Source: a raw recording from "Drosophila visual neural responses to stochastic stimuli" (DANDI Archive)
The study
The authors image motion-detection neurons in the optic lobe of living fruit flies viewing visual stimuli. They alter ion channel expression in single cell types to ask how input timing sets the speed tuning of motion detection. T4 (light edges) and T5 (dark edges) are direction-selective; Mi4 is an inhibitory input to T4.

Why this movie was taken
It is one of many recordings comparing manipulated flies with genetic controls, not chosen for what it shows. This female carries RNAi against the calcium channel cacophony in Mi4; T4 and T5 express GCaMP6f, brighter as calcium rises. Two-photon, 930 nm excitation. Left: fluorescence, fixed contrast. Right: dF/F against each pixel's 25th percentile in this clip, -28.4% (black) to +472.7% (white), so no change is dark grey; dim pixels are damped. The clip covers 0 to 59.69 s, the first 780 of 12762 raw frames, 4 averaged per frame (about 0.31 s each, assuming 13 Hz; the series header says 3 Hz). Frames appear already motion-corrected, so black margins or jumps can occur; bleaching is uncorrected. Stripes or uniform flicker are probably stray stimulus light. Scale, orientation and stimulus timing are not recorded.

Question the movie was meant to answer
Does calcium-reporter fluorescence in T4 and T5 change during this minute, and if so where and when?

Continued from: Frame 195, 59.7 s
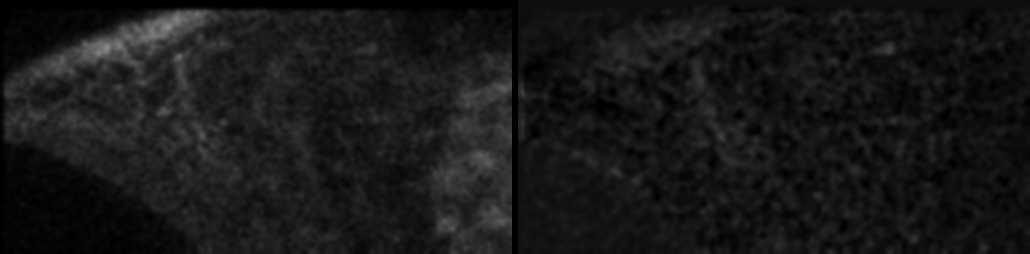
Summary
T4 and T5 compare delayed signals from neighbouring points in visual space, T4 for light edges and T5 for dark. Their dendrites lie in medulla layer 10 and lobula layer 1, and their terminals fill four lobula plate layers [PMC6338461, PMC4496578]. Mi4 inhibits T4, so losing cacophony there should weaken that input.

In this fly, T4/T5 calcium rose in bouts. A brief response at 0.3 s was followed by quiet to about 8 s. The edge band, probably T4 dendrites, then lit up with beaded axons at 8.3-9.8 s, and a wave crossed the broad neuropil, probably lobula plate, from the upper border to the deep side at 11.7-14.5 s. At 23.7-26.8 s the concave margin, probably T5 dendrites, and the plate were crossed in the same direction. After quiet to 32 s, band and plate responded again, now from deep side to border at 32.6-36 s, with a band rebound at 38 s and a chain fading by 41 s. The margin and plate were crossed in this reversed direction at 45.2-49 s, and the narrow end lit at 50.8 s. The neurons then rested, until the band began to rise at 59.4 s.

A weak, uniform glow in unlabelled tissue, probably light from the display, rose at 8-15, 33-39 and from 58.5 s and fell at 21.5-28 and 46-52 s. Four other flies of the study, three of them genetic controls, show much the same course, so it is probably part of the stimulus sequence.

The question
Yes: T4/T5 reporter fluorescence clearly changes, mainly at about 8-16, 20-27, 32-41 and 44-53 s. With the uniform glow removed, the band rose by about 80-110% during brightening but at most about 20% during dimming, while the margin rose by about 40-60% during dimming and stayed near zero as each brightening began. The strongest evidence is the saturated arbor and its bent process at 12.3 s, the saturated central arbor at 24.3 s, and the paired beads with the active band at 33.5 s. One presumed soma roughly doubled at 15.1 s; most somata changed little. Branching, moving signals exclude uniform stray light, though the glow lifts the whole field and focus shifts blur some outlines. The movie answers where and when clearly, within an uncertain frame rate. T4 and T5 can be told apart only by dendrite location, and one fly cannot show a Mi4 knockdown effect.

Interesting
1. The band responds as the scene brightens and the margin as it darkens. This is what T4 dendrites and T5 dendrites should do, and their facing positions fit. Confidence is moderate to high; the band's tip at 50.8 s, active while light fell, is an exception. Repeat with T4- or T5-only drivers and a layer marker.

2. Activity crosses the lobula plate in about three seconds in every sweep, border to deep in the first light and dark sweeps and deep to border in the second pair. One edge, first moving one way and then the other, would explain this. Confidence is moderate, since the stimulus is not recorded. Align responses to stimulus timing and map receptive fields with single bars.

3. Quiet during steady bright and dark periods suggests that these neurons answer moving edges rather than light level. A process at the upper border, strongest at 20-23 and 44.6 s under steady or just-dimming light, does not follow this. Confidence is low to moderate. Compare flashes with moving edges, and compare several knockdown flies with controls.

